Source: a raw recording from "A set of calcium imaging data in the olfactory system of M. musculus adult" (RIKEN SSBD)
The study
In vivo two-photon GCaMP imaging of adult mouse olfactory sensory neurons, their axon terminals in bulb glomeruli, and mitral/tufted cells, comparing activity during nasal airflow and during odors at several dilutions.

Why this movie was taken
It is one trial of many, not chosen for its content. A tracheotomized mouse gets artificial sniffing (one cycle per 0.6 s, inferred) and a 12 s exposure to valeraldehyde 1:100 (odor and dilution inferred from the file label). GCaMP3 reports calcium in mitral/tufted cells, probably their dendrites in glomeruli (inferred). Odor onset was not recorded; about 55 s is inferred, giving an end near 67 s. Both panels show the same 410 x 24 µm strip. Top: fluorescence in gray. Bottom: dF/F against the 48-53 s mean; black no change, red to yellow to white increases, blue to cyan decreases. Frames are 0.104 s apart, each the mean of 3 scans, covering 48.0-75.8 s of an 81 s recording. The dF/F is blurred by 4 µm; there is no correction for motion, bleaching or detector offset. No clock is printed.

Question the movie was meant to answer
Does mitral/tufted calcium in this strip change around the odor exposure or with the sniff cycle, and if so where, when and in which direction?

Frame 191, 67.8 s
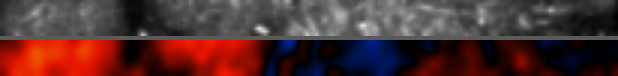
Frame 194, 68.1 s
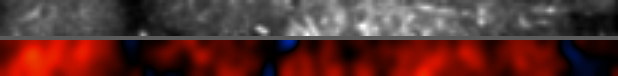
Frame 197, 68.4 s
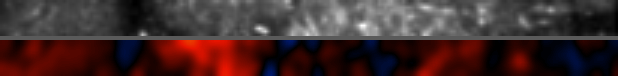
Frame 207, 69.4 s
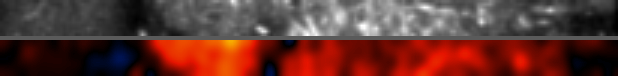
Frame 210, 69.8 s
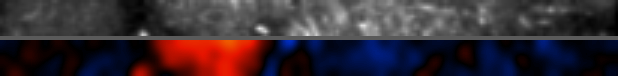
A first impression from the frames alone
The strongest glomerulus skips one sniff volley at odor offset, then regains its pulses over several sniffs. Seen: after a large pulse near 67.1 s, the expected pulse near 67.6 s is absent while the bright tuft still pulses. Calcium drains to about 11% by 68.1 s. Pulses then return at about 19% (68.3-68.4 s), at least 36% (68.9 s) and 42% (69.6 s). Simple odor washout should give steadily shrinking pulses, not a gap followed by growth. Known: periglomerular GABA can act presynaptically for hundreds of milliseconds, and mitral cells can be inhibited after strong firing. Inference: inhibition or depressed release outlasts the odor and then wears off while residual odor still drives the cells. A valve-switching artifact, such as a brief clean-air pulse followed by residual odor, would look the same.

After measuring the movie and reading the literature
Strong glomerulus misses one sniff after odor ends
In four of four trials in one field of view, the glomerulus driven most strongly by a 12-second odor shows no pulse for one sniff as the odor ends, then regains growing pulses over the next two sniffs, but the films cannot say whether the odor delivery, the nose or the brain causes this.

The cause of this event cannot be tested here: there is no odor trace, no sensory-axon movie and no drug, and the odor's end is not recorded. What can be tested is whether it happens, and it does.

During the odor, the first-responding glomerulus (G2) pulses with every artificial sniff on top of a large sustained calcium rise. In this movie it peaks at 67.05 s, then drains through the next sniff to 0.22 dF/F at 68.10 s, while the bright tuft peaks on time at 67.57 s. G2's pulses return at 0.16 and then 0.54. In 4 of 4 trials there is no G2 pulse in the skipped sniff, a small one next (0.16-0.26) and a larger one after that (0.38-0.54). Every frame in the skipped sniff falls, and the colour panel agrees. Regrowth is mostly complete by the second returning sniff, faster than 'several sniffs'.

Motion, saturation, clipping, repeated frames and a stop in airflow do not explain it. Averaging three scans still leaves about six frames per sniff, and the excerpt covers the event. The unsubtracted detector offset changes percentages but not order.

Two measurements bear on cause, and they disagree. Before odor, G2 pulses slightly to air alone. That pulse should survive a simple loss of odor, yet it seems absent in the skipped sniff in 3 of 4 trials; trial 14 is undecided, with a weight up to 0.52 under another decay shape. This favours a loss of responsiveness. The left glomerulus (G1) speaks the other way: its modulation is smaller in the skipped sniff than in the next in 3 of 4 trials, as expected if the odor itself dipped and came back. Trial 12 shows the reverse. G1 also loses its own airflow pulse after the odor in 4 of 4, which again suggests a lasting change in driven glomeruli.

Odor delivery is therefore the largest single explanation (about 40%), sensory adaptation next (30%), bulbar inhibition or depressed release third (25%). The first reader's inhibitory reading is possible but not shown; unreduced tuft pulses mean that it would have to be local.

The nearest paper that I opened reports locust projection neurons falling below baseline after an odor. What is left as new is the one-sniff gap and regrowth in mouse glomerular calcium, in one glomerulus of one field, four trials. The probable source paper could not be read and may plot these trials. A photoionization trace with sensory-axon imaging would decide.

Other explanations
1. Odor delivery (about 40%, the largest single cause): the valve switch gives one sniff of nearly clean air, then odor held in tubing or mucus returns. For: tied to odor end in 4 of 4; G1 dips and returns in 3 of 4; no valve or photoionization record. Against: loss of G2's airflow pulse in 3 of 4; in trial 12 G1 is larger in sniff 0 than in sniff 1.

2. Sensory-neuron adaptation (about 30%): receptors adapted to strong odor fall silent when it drops, then recover. For: could silence odor and airflow responses together, since both use the same cells (established knowledge). Against: the peripheral habituation in PMC4585128 recovers over minutes, not 1-2 s. Untested here.

3. Bulbar inhibition, mitral after-inhibition or depressed release (about 25%): the reader's idea. For: a duration of one to two sniffs is plausible. Against: tuft pulses are not reduced in sniff 0, so it would have to be local. Untested here.

4. Imaging or analysis artefact (about 5%): motion, saturation, clipping, airflow stop, decay masking. Against: checks. The mean of 3 scans (0.104 s) gives about 5.7 frames per sniff, too fine to erase a pulse decaying over about 0.4 s; the excerpt contains the whole event; the narrow strip could miss other parts of G2. Unsubtracted offset changes percentages, not order.

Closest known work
Nearest opened: PMC5457525 (passages), Saha 2017. Locust projection neurons active during an odor fall below baseline after it ends. Same: silence at offset in driven second-order neurons. Left as new: in mouse glomerular calcium, the gap lasts one sniff and pulses then regrow.
PMC4219419 (passages): mouse mitral cells occasionally show off-responses; none were detected in tufted cells in almost 1000 pairs. Differs: traces filtered with a 1 s window.
PMC3610170 (passages): sniff-triggered mitral/tufted calcium in mouse glomeruli. Differs: no offset gap and regrowth in the passages seen.
PMC4585128 (passages): peripheral habituation after 30 s of odor. Differs: minutes.
PMC8578712 (passages): GABA-B block increases odor-evoked calcium in sensory terminals under artificial inhalation. Differs: no offset gap in the passages seen.
PMC4994068 (passages): presynaptic GABA receptors sharpen odor responses in fly sensory terminals, offset included. Differs: fly, no sniffing.
PMC5960692 (passages): fly post-odor calcium responses. Differs: persistence.
PMC3578271 (passages): mouse juxtaglomerular cells with OFF excitation. Differs: opposite sign.
PMC7378796 (passages): sniff-locking; used for the Iwata reference.
PMC8275716 (opened, no match for offset terms). Not in the open collection: PMC7406285, PMC6474342, PMC3761593.

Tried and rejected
Airflow stop: tuft pulses continue. Motion: steady through the event. Saturation and clipping in G2: negligible. Duplicate frames: none. One-off event: 4 of 4. Choice of tau: same order. Other decay shapes: weaken the airflow-pulse result in trial 14. Injection of a resting pulse: recovered at 0.74-1.17 in three of the windows tried and 0.63-1.45 over all four; nearly linear in the fit, so it shows sensitivity only. G1 as an odor meter: favours an odor dip in 3 of 4 and opposes it in trial 12, so it cannot decide. Separating valve from sniff timing: impossible, sniff 0 falls 12.1-12.2 s after G2 onset in every trial.

